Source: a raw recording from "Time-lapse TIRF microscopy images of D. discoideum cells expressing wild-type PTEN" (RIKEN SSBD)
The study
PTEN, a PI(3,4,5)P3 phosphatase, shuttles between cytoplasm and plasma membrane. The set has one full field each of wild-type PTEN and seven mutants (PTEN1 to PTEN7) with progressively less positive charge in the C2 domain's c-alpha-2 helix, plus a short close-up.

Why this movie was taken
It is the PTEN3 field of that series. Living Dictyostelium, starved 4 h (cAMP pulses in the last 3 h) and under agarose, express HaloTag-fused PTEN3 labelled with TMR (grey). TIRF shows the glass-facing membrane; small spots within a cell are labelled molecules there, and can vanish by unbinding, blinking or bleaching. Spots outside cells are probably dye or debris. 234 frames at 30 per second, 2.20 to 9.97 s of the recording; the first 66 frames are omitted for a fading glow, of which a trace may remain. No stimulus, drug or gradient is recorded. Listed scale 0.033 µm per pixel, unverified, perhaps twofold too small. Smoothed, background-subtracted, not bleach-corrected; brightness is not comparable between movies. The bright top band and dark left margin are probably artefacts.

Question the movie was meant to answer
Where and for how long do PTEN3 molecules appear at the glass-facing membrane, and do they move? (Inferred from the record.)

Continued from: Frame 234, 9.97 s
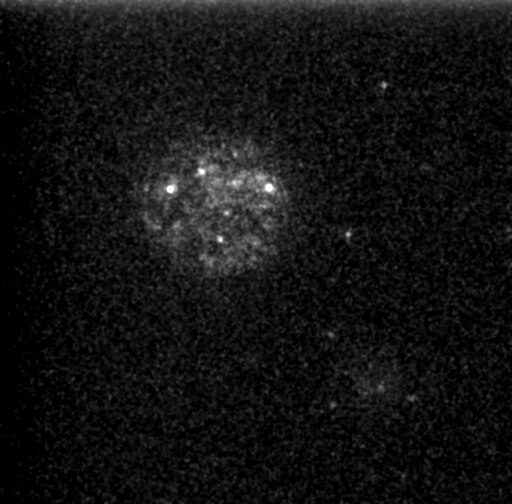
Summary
PTEN keeps a *Dictyostelium* cell polarised by removing PIP3. In other work it shuttles between cytosol and membrane, and basic residues stabilise its hold on anionic lipids (PMC7048775). PTEN3 lacks some charge in the cα2 helix, yet it still reaches the basal membrane.

From 2.20 to 9.97 s one cell kept a broad, rounded contact with no clear protrusion, while spots came and went within it. Half of the resolved visits lasted about 0.07 s or less and only about one in six exceeded 0.2 s. Longer ones included the flank molecule (2.50-2.87 s) and an upper-margin one (8.97-9.64 s). Crowded moments at 6.67, 7.17 and 9.34 s stayed within ordinary scatter and quickly passed. A cluster inside one flank lasted from 7.97 to about 9.5 s. Haze flickered throughout, probably from unresolved molecules and cytosol.

A few spots lasted seconds. The edge spot (to 8.37 s) and the close-pair survivor (to the end) crept slowly, while the low site did not move.

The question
The movie answers partly. Location is clearest: PTEN3 appears across most of the contact, but haze is steadily about 1.5-1.8 times stronger toward the upper flank than toward the weakest side, and landings are denser there too. More PTEN3 binding or closer apposition to the glass could cause this.

Duration is approximate, because blinking, dim spots and bleaching shorten apparent stays. Bleaching is probably minor for short visits: immobilised TMR bleaches at about 0.1 per second in related recordings (PMC6203803). Dye on glass is also minor, since flashes outside the cell are some 20 times rarer per area. In the wild-type field, counted the same way, about half of the visits exceed 0.2 s and a third exceed 0.5 s, against about 16% and 8% here. Static test spots of equal length were recovered similarly in both movies. Charge loss therefore probably shortens binding, but this compares one cell with one cell.

Movement is least certain. Most short visits end without resolved sliding, and fast diffusion would merge into haze. A molecule near the centre slid about 0.2 µm at 2.80-2.87 s, within the mobility reported for bound PTEN. The apparent displacement near the edge at 5.40 s was two overlapping molecules. In the wild-type field most long-tracked molecules move; here most barely do.

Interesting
1. Two long-lived spots creep with the cell. The edge spot and pair survivor each move about 0.25 µm at the listed scale by 8.2 s, in different directions, with apparent diffusion near 0.001 µm²/s, below the stable state reported for wild-type PTEN (about 0.01, PMC6203803). The low site is indistinguishable from spots on glass. The movers may be PTEN3 on cortex-linked membrane or in an aggregate. Moderate to high confidence that they move, low for the cause; track them with a cortical actin marker and dye-labelled cells lacking HaloTag.

2. Haze and landings persistently favour one side, where the cluster forms. This could reflect anionic lipid enrichment or closer contact. Moderate confidence in the bias, low for the cause; co-image PI(4,5)P2 and PIP3 reporters with a membrane dye.

3. The 7.97-9.5 s cluster gains and loses spots, then ends. It could be repeated binding at a favourable patch, a blinking aggregate or a docked vesicle. Low confidence; use two-colour HaloTag labelling and a vesicle marker, and count bleaching steps.

